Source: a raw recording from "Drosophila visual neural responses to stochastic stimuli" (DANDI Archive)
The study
The authors alter ion channel expression in single cell types of the Drosophila motion-detection circuit and ask how the timing of excitatory and inhibitory inputs sets its speed tuning. T4 (light edges) and T5 (dark edges) are direction-selective; T4 is excited by Mi1 and Tm3 and inhibited by Mi4 and CT1.

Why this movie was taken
It is one of many recordings from manipulated and control flies, not chosen for its content. It shows the optic lobe of a living female fly overexpressing the potassium channel slowpoke in Mi1; the cells imaged are T4 and T5, with GCaMP6f (brighter when calcium rises). Left: fluorescence, fixed contrast. Right: dF/F against each pixel's 25th percentile in the clip, black -31.9%, white +239.1%. The clip is the first 780 of 12762 raw frames, 4 averaged per frame: 195 frames about 0.31 s apart, 0 to 59.69 s at the stated 13 Hz (a header says 3 Hz, taken as an error). Visual stimuli were used, but what was shown and when is not stored. Stripes or uniform flicker are probably stray stimulus light. Frames appear already motion-corrected, so black margins and jumps may occur; bleaching is uncorrected. Scale and orientation unknown; no structures labelled.

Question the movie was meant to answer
Does T4/T5 calcium change during this clip and, if so, where and when? It may be uneventful.

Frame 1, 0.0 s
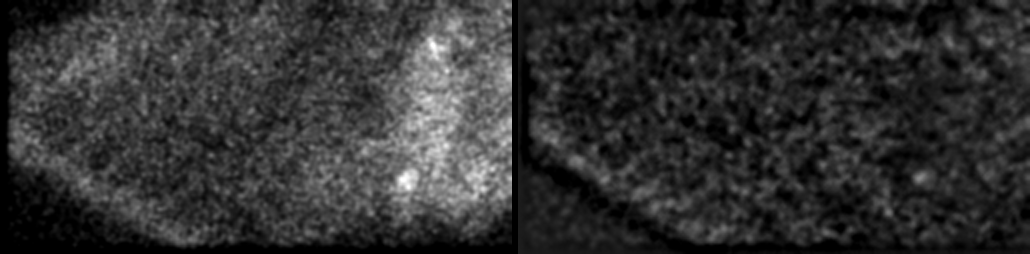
T4 and T5 are the fly's first direction-selective neurons in the motion pathway. In other work, T4 dendrites in the innermost medulla and T5 dendrites in the first lobula layer [PMC6797552] compare signals from neighbouring points in space, and their axons sort by preferred direction into four lobula plate layers [PMC5582866]. T4 fires calcium when excitation from Mi1 and Tm3 arrives in the right order relative to inhibition from Mi4 and CT1. Here Mi1 carries extra slowpoke, a calcium-activated potassium channel that should hasten repolarization and so probably reshapes the timing of T4's excitation. T5 does not depend on Mi1 in the same way, so the dark-edge pathway may be less affected.

At the start the T4/T5 population appears quiet. GCaMP6f gives a dim signal across a broad neuropil and a stronger one in a band beside it. In other work T4 and T5 somata share the rind of the lobula plate [PMC6797552], so the band may be that rind, though nothing here is labelled. The dF/F is fine speckle without coherent layers or columns, as expected from photon noise at rest. The tissue is displaced by about 3% of the frame height, so the faint rise along its margin and at one compact spot in the band is probably movement, not calcium.

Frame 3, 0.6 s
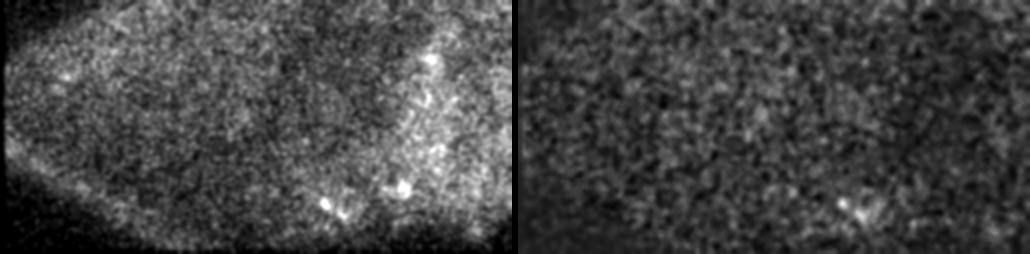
T4 and T5 processes throughout the dim neuropil brighten together between 0 and 0.6 s, by about a third, while the bright band gains less than a tenth. The background outside the tissue hardly rises, so this is mostly GCaMP6f signal and probably a broad, brief calcium rise. Other flies recorded with the same protocol brighten at the same moment, which suggests a response to the start of scanning or of the screen rather than to something specific to this fly.

Within this broad rise, two neighbouring compact spots near the tissue edge, beside the strongly labelled band, stand far above their own baseline; they were not distinct at 0.3 s. A rise within about one displayed frame fits calcium entry through voltage-gated channels in a few strongly driven processes. Whether these are T4 or T5 is unknown. The small brain displacement of the first frame has settled, so movement explains this poorly.

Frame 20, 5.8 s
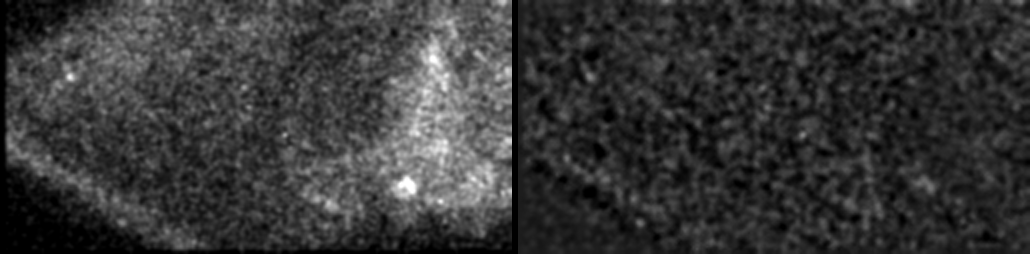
The broad rise across the T4/T5 neuropil decays: it peaks at 0.6 to 0.9 s, loses about half of its gain by 1.8 s and then sinks slowly to 5.8 s. The early part is too fast for bleaching and fits calcium extrusion and buffering after a brief drive, with GCaMP6f following over some tenths of a second to seconds.

The two spots by the tissue edge stay strong at 0.9 s, then lose most of their excess by 1.2 to 1.5 s, so the rise there was brief. The site is weakly raised again at 2.5, 3.1 and 4.6 s, close to the noise, and is near baseline at 5.8 s. These flickers could be small further depolarizations of the same processes or slight focus changes. The band's compact spot rises a little at 5.8 s and is similarly ambiguous. Nowhere does a layer or column of T4/T5 stand out, so after the opening response the population is at rest.

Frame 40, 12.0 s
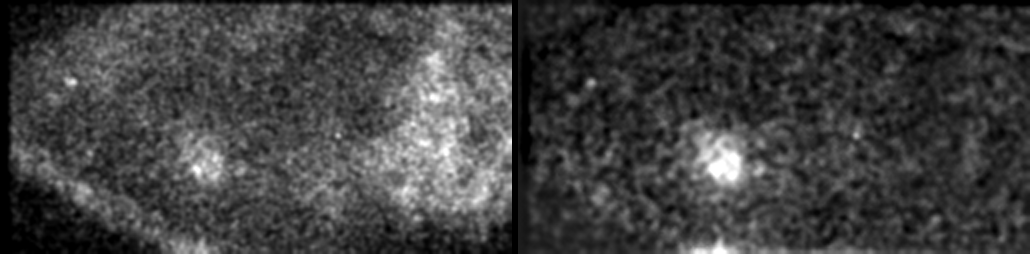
T4 or T5 processes begin to fire in sequence, the clearest event so far. Calcium first rises at the tissue edge at 11.1 s, in small foci between the margin and the bright band, then in a larger group deeper in by 11.4 s, a compact core at 11.7 s and an intense patch with a weaker halo by 12.0 s. Each step lies farther into the dim neuropil, about a fifth of the frame height in all after correcting for brain shift, so one displaced structure does not explain it. In other work the lobula plate keeps a map of visual space [PMC5047565], and a moving edge should excite neighbouring columns in turn like this.

The background outside the tissue has been brightening since about 9.5 s, probably stray light from a screen getting brighter. A bright edge would drive T4 rather than T5, so these are probably T4 processes. Other flies, including a tetanus-toxin control, show travelling activity at the same time, which points to a shared stimulus. The margin signal begins to brighten at 12.0 s.

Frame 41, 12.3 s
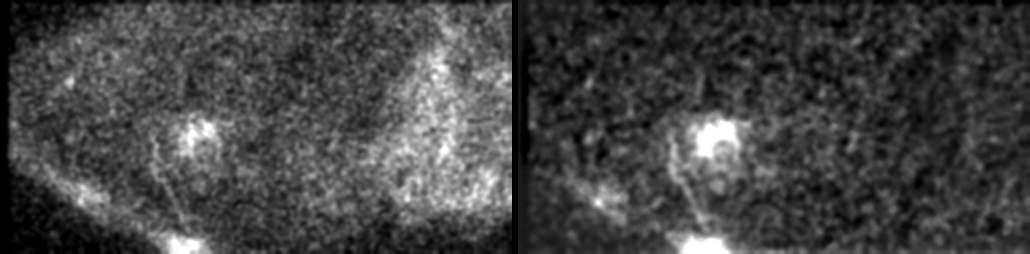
The wave of T4 activity moves on, and a thin, kinked process lights up from a very bright spot in the margin strip to beside the active patch. In other work each T4 carries signals from dendrites in the innermost medulla back to a lobula plate layer through a fibre between the two, and a second fibre leads to its cell body [PMC6797552]. The margin strip could therefore be the dendritic layer, the patch axon terminals and the process a T4 axon or cell-body fibre. Another slowpoke fly shows a similar process at nearly the same moment, which argues against a chance shift of focus. The process is not seen to join the patch, so a single cell is only a guess.

The patch stays strongly raised and its core lies farther from the margin with a new shape, as expected if the next columns are recruited while earlier ones fade. The brain shifts by only a few pixels meanwhile.

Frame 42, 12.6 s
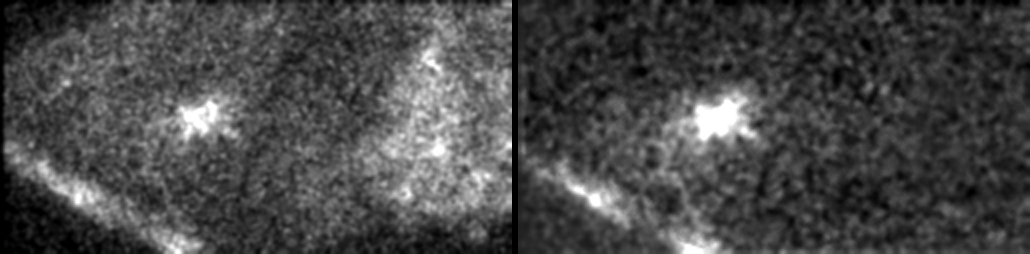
The travelling T4 activity now centres on a branched patch still farther from the margin, with a compact bright core and short radiating processes. It could be one neuron's terminal or a few intermingled ones. It is at the top of the dF/F scale, so calcium there is near its highest for this sweep, while territory nearer the margin that was bright at 12.0 s is already fading. Recruitment ahead and clearance behind explain the changing outline better than a focus change, because the patch moves far more than the brain does.

The margin strip lights up along much of its length, and its brightest point has moved along it since 12.0 s. Paired travelling activity in strip and patch fits a bright edge crossing two retinotopic maps, for example T4 dendrites and T4 terminals, though the compartments are unlabelled. The margin spot is thus part of this strip rather than a single cell body. The thin process fades to a faint trace, as calcium clearance or a small shift could produce.

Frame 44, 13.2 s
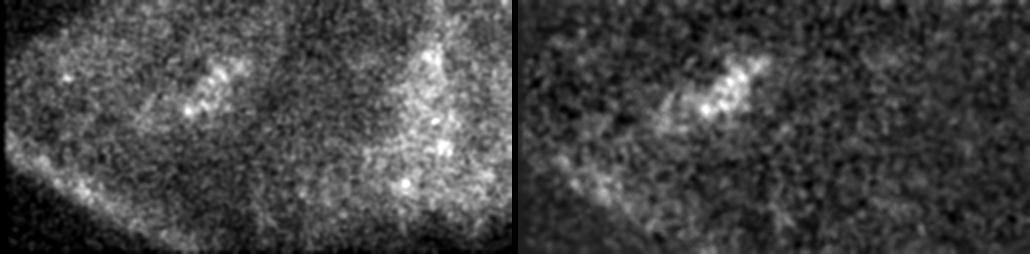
The wave of T4 calcium continues away from the margin and weakens. The compact core becomes an oblique strip by 12.9 s with a weaker extension toward the margin, and at 13.2 s it separates into several bright puncta, each step farther on. The puncta are probably varicosities or neighbouring terminals in one lane of neuropil, so several cells rather than a single arbor. Any one place stays above half its peak for only about 0.6 to 0.9 s, which fits brief calcium entry as an edge passes, followed by extrusion and buffering at the speed GCaMP6f can report.

The margin strip also fades, after its brightest part has jumped well along it by 12.9 s, as if the same edge were leaving that map too. The brain shifts by no more than a few pixels over this time, so loss of focus is not needed to explain the fall. The rest of the neuropil and the bright band show no matching response.

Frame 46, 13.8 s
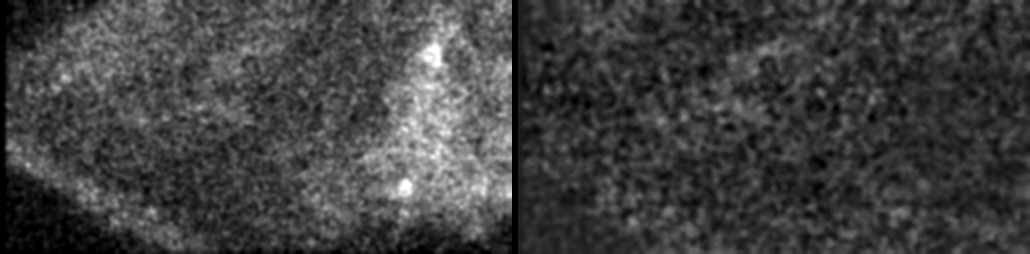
The T4 wave reaches the far side of the imaged neuropil and ends. At 13.5 s activity is a smooth wedge near the edge of the field with a weaker strand trailing back toward the margin, and by 13.8 s only faint streaks barely above the noise remain. The sweep has crossed about two thirds of the frame height in roughly 2.5 s. It probably stops because the edge has passed the part of visual space mapped here, and the last processes then clear their calcium. The replacement of puncta by a wedge is recruitment of the next terminals along the lane, not one arbor changing shape.

The margin strip fades over the same interval. The background outside the tissue stays brighter than before the event, which fits a screen left lit by the passing edge. The bright band's spots blur and return, but with shifts of a pixel or two these are small focus changes beside the main event.

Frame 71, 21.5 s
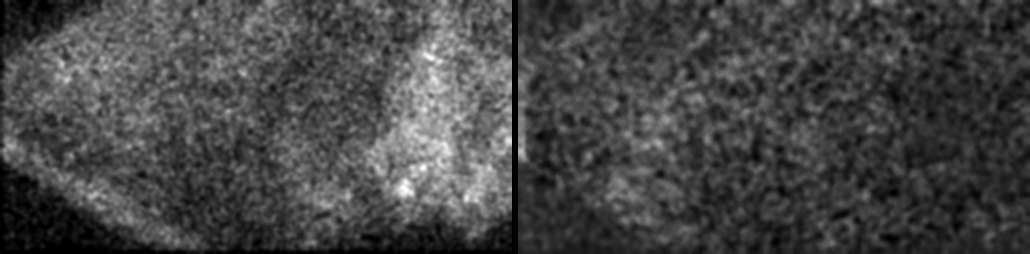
T4 and T5 show no travelling activity for most of this interval, although the background suggests that the screen is still bright. The processes therefore respond to the passing edge and not to steady light, as motion detectors should. The last streaks of the earlier episode are gone by 15.1 s and no layer or column stands out through 20.3 s. Isolated dots at 16.3 and 20.3 s are too brief and small to distinguish from noise.

From 20.6 s the dim neuropil brightens diffusely, by about a fifth, and stays so through 21.5 s; the part nearer the margin and the margin strip share the rise, while the bright band hardly changes. It shows no front that moves across the neuropil, and other flies have no such rise at this time, so it is probably particular to this fly. Weak calcium entry across many T4/T5 processes, perhaps with the fly's own movement or a state change, could produce it; a slight focus change cannot be excluded.

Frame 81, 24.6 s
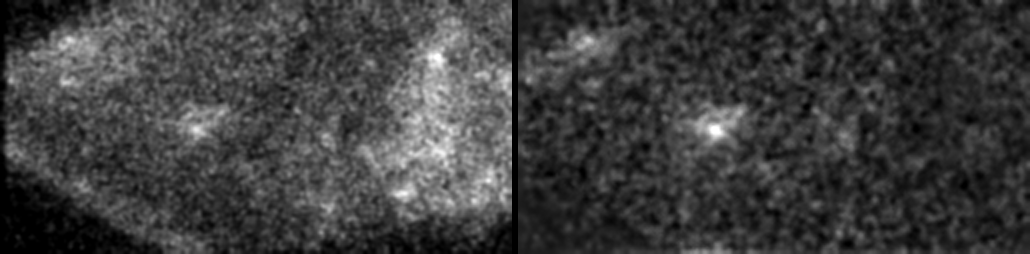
T4/T5 processes become active in sequence again, in three places. The diffuse rise of 21.5 s is gone by 22.2 s. Calcium then rises near the tissue edge beside the band at 23.1 s, in a broad weak strip at 23.7 s, and in steps farther from the margin until a compact, branched focus stands in the middle neuropil at 24.6 s. A second group nearer the bright band travels alongside, brightest at 24.3 s as a compact focus, and a third appears by 23.7 s at the outer tissue edge and moves along it. Brain shifts are a few pixels only.

This is the same direction of travel as at 12 s, but the background outside the tissue is now falling, so a dark edge probably crosses the screen and T5 is the likelier responder. The margin strip stays near baseline, as T4 dendrites should for a dark edge, and the outer-edge group could be T5 dendrites. Other flies show travelling activity at this time too.

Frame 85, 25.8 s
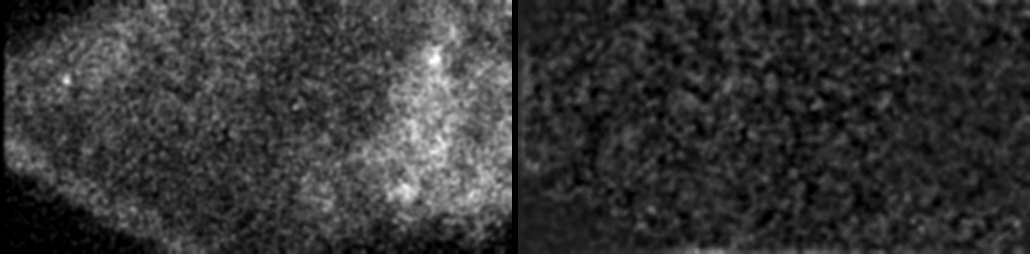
The wave of T4/T5 activity finishes its passage and the processes return to rest. The middle focus loses its sharp core by 24.9 s and continues as a diffuse glow, a little farther from the margin at 24.9, 25.2 and 25.5 s, before it is lost in noise by 25.8 s. The group at the outer edge also slides farther along that edge while fading, and is nearly gone by 25.2 s. Weaker activity at each step, with quick clearance behind, fits a dark edge leaving the mapped part of visual space and calcium being extruded and buffered.

The background outside the tissue drops through this interval and is back near its first-seconds level by 25.8 s, which supports a screen that has gone dark. Other flies, including genetic controls, end their activity within about the same two seconds. The bright band's main spots look similar at 24.6 and 25.8 s although the focus is gone, so a focus change is a poor explanation.

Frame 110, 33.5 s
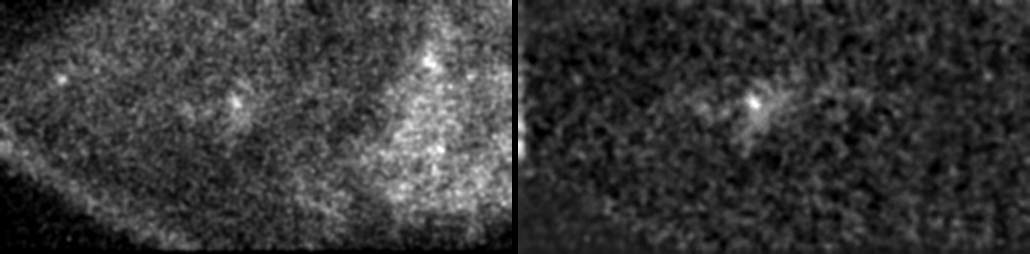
T4 processes probably start a new sweep, this time from the far side of the neuropil. After about 7 s of rest a faint glow appears well away from the margin at 33.2 s, and by 33.5 s a compact core with weaker radiating arms nears the top of the dF/F scale slightly closer to the margin. This form suits a terminal arbor or a few intermingled ones, with GCaMP6f reporting calcium entry within the last few tenths of a second. Through 32.9 s no layer or column stands out; a faint glow at 32.3 s barely exceeds the noise.

The background outside the tissue is rising again, so a bright edge is probably crossing, now from the other side. Other flies show activity starting at the far side within the same second, which again points to the stimulus rather than to this brain's movement. The brain shifts by a pixel or two over this onset, and the rim signal at the margin is that displacement.

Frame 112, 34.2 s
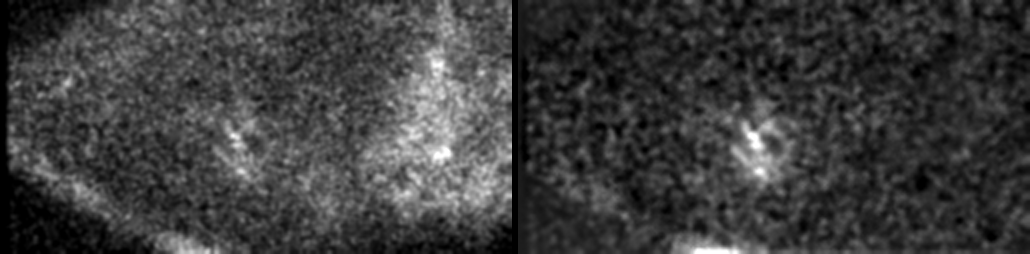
The T4 wave now travels toward the margin, opposite to the 12 s and 24 s sweeps. The core of 33.5 s gives way at 33.8 s to a larger one that saturates the dF/F scale, with a beaded side branch, and at 34.2 s to two puncta joined by thin processes, the lower one nearer the margin still. Neighbouring terminals are probably recruited in turn, with calcium already falling in the earlier core.

At the same depth this activity lies in a lane closer to the bright band than the lane used at 12 s, with little overlap. In other work T4 and T5 axons with opposite preferred directions end in adjacent lobula plate layers [PMC5582866], so the two lanes are probably two such layers. The margin strip brightens strongly again, as it did with the earlier bright edge and not at 24 s, which supports reading it as a T4 compartment. The brain shifts by a few pixels, far less than the active site moves.

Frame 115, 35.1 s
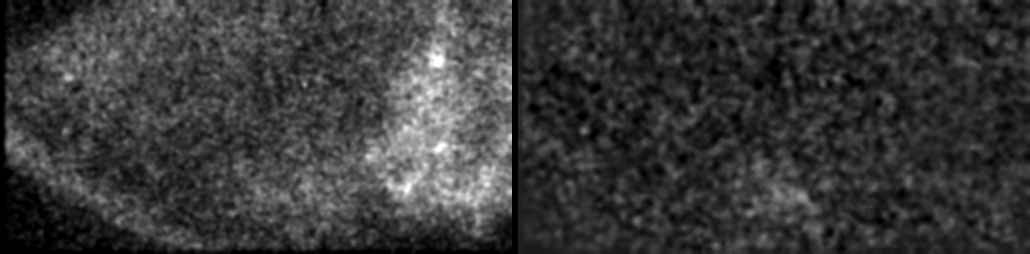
The T4 wave runs on to the margin side and ends. By 34.5 s a two-lobed core saturates the dF/F scale around the lower punctum of 34.2 s while the upper punctum has nearly gone; it gives way to a moderate oblique strip at 34.8 s and a faint glow still nearer the margin at 35.1 s. Successive calcium entry into neighbouring terminals, each cleared within several tenths of a second, would produce this progression. The 34.5 s core is the strongest of this sweep, and the whole passage has taken about two seconds.

Activity stays in the lane nearer the bright band throughout, so these are not the same processes as at 12 s despite their similar shapes. The margin strip fades alongside, as expected when a bright edge leaves both maps. The brain's few-pixel shift runs in the same direction for a moment but covers only a fraction of the distance. The rest of the population stays quiet.

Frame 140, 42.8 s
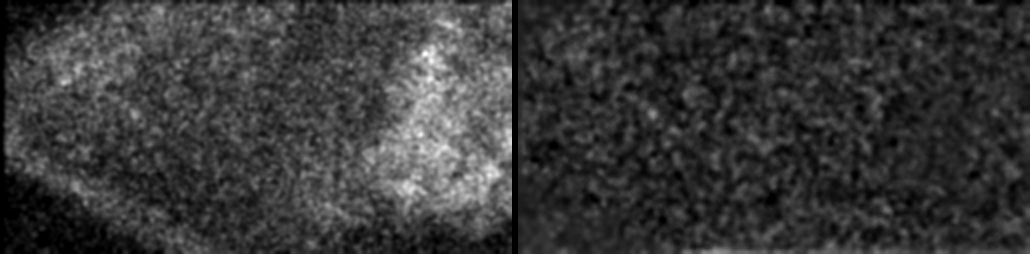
T4 and T5 fall silent although the background outside the tissue stays high, so the screen probably remains bright. Steady light without a moving edge does not keep these cells active, which is what motion detectors should show. The last glow near the margin is gone by 35.4 s, as expected once calcium entry stops and extrusion finishes, and no travelling patch appears through 42.8 s.

The dim neuropil is slightly and diffusely raised from about 35.7 s and settles by about 38.8 s. It has no moving front or layer structure. Stray light adds part of it, and weak activity shared by many processes or a small focus change could add the rest. A faint dot at 40.3 s does not persist.

The bright band still loses and regains its sharp spots, and the tissue shifts enough to leave a rim signal at its edge, yet no arbor-like patch appears. Small brain movements of this kind are therefore not sufficient to create the travelling episodes.

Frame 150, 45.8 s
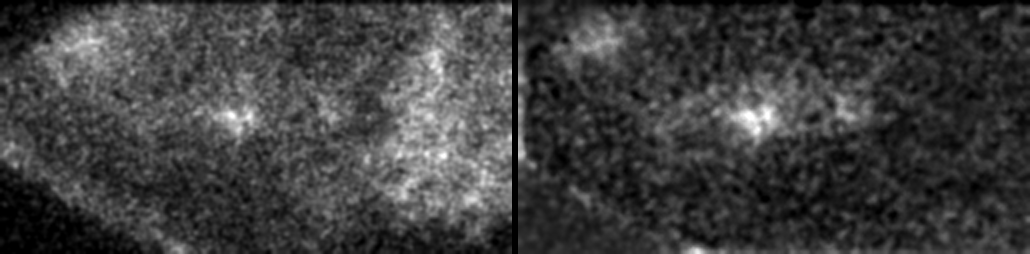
T4/T5 processes begin another sweep after about 10 s without travelling activity, starting again from the far side. A faint oblique strip rises beside the bright band at 45.2 s, a broad weak patch in the middle neuropil and one at the outer tissue edge follow at 45.5 s, and by 45.8 s a lobed core in the middle nears the top of the dF/F scale. The group beside the band has meanwhile moved nearer the margin, and the outer-edge patch strengthens. Calcium entry into separate retinotopic maps, all crossed by one moving edge, would explain three groups starting together.

These are the same three places that were active at 24 s, and the margin strip is again quiet, so T5 and a dark edge are the likelier cause. In a control fly whose stray light is easiest to see, the background begins to fall from about 45 s, which fits. The brain shifts by a few pixels only. Other flies show travelling activity at this time.

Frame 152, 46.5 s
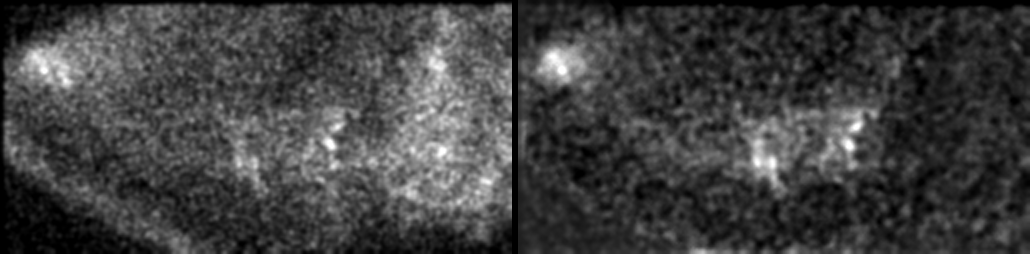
All three groups of T4/T5 processes are active together and travel together. The focus nearer the bright band joins the middle core near the top of the dF/F scale by 46.2 s, and the outer-edge patch strengthens and becomes more compact through 46.5 s. Both inner groups move toward the margin by a similar step, and by 46.5 s they break into smaller puncta, probably individual varicosities or terminals. The outer-edge patch slides along its edge. A weak haze between the two inner foci may be neighbouring processes depolarized less strongly, or out-of-focus branches.

A matched advance in separate places is what one edge crossing several maps of the same visual space should produce. It is several times larger than the brain's shift, so movement is not its cause. The middle group lies in the lane nearer the bright band, the one used by the sweep at 34 s, so cells with the same preferred direction probably respond to bright and dark edges there.

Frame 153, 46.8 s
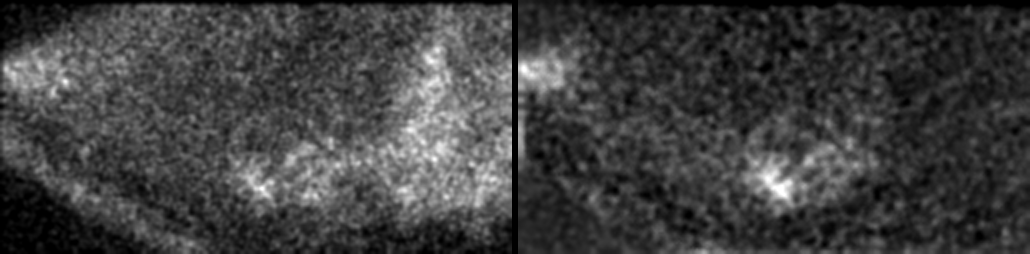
The three T4/T5 groups keep advancing toward the margin. The middle group holds near-maximal GCaMP6f signal in a compact core with short radiating arms, now clearly nearer the margin, so new terminals have taken over from the puncta of 46.5 s. The group nearer the bright band moves the same way while falling to a weaker, more diffuse patch, and the outer-edge group slides farther along its edge and weakens. Calcium is thus entering ahead and clearing behind in each map.

The outer-edge and middle groups move in different directions, which sideways drift cannot do. The brain itself shifts by only a pixel or two between these frames. Separate retinotopic maps that run at an angle to each other, such as T5 dendrites in one neuropil and T5 terminals in another, would show this when one edge crosses them. The bright band changes texture a little, so slight defocus may add to the apparent loss beside it.

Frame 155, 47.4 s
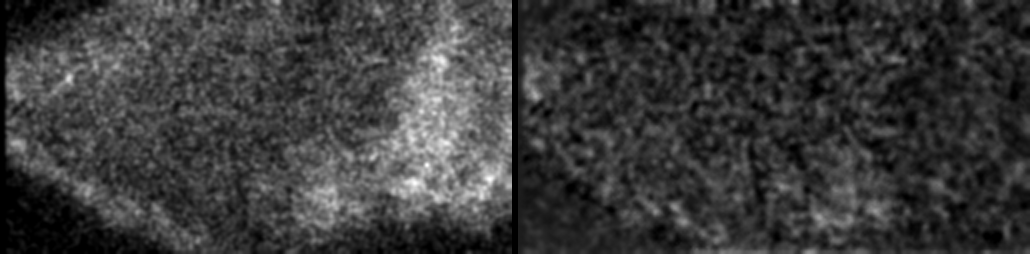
The sweep of T4/T5 activity reaches the margin side and ends about two seconds after it began. The middle core weakens and splits into puncta at 47.1 s, in a row of similar puncta reaching toward the bright band, and by 47.4 s only a weak glow remains at the band end near the tissue edge. The outer-edge patch moves a last step along its edge as it fades. Activity stops where each map leaves the imaged tissue, which fits an edge passing out of the mapped visual space, followed by calcium extrusion and buffering.

The background outside the tissue falls at this time, so the screen is probably going dark, as expected for the dark edge inferred from the quiet margin strip. The brain shifts by about five pixels and a thin process comes into view at the tissue edge, but the fading sites have already travelled many times that distance. A focus change may sharpen the drop without creating it.

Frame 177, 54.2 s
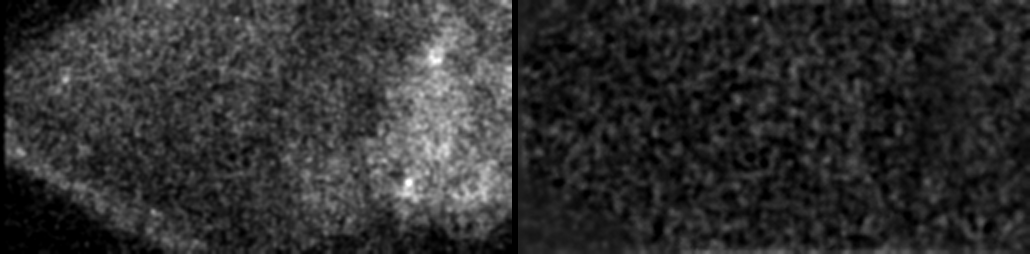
T4 and T5 return to resting calcium and stay there from 47.7 to 54.2 s. The weak glow left beside the bright band at 47.4 s has sunk into the noise by 47.7 s, as expected once calcium entry stops and the last of it is extruded, and none of the sites active at 46 s lights up again. No front, layer or column stands out in any frame. The background outside the tissue stays low, so the screen is probably dark and still, and these motion detectors have nothing to respond to.

The brain keeps shifting sideways by a few pixels, and the band's sharp spots come and go, with a middle one replacing the lower at 49.5 and 52.9 s. None of this produces an arbor-like patch. By 54.2 s the band's two main spots are back much as at 45.8 s, yet the dim neuropil is at baseline, so ordinary movement and focus changes do not imitate the travelling events.

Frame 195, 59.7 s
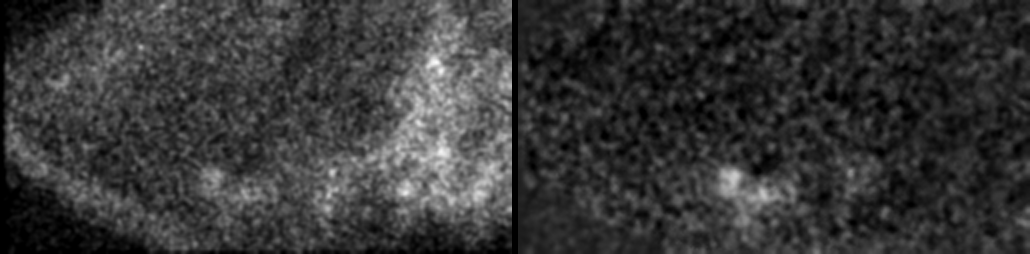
T4 processes probably begin another sweep in the last half second of the clip, after about 11 s of rest. A small rise at the margin side appears at 59.1 s, a broader weak patch slightly deeper at 59.4 s, and by 59.7 s two neighbouring lobes in the dim neuropil are moderately to strongly raised, with a weaker extension toward the margin and a faint patch nearer the bright band. The active site moves away from the margin, the direction taken at 12 and 24 s, and lies in the lane used then. Calcium entry into successive terminals would produce this, but the clip ends before any decay.

The background outside the tissue has been rising since about 58 s, so a bright edge is probably crossing, as at 12 s, and other flies begin a response in the same second. The margin strip is still near baseline, which it also was when the 12 s sweep had come only this far. Onsets are now 10 to 14 s apart, as an alternating edge stimulus would give.

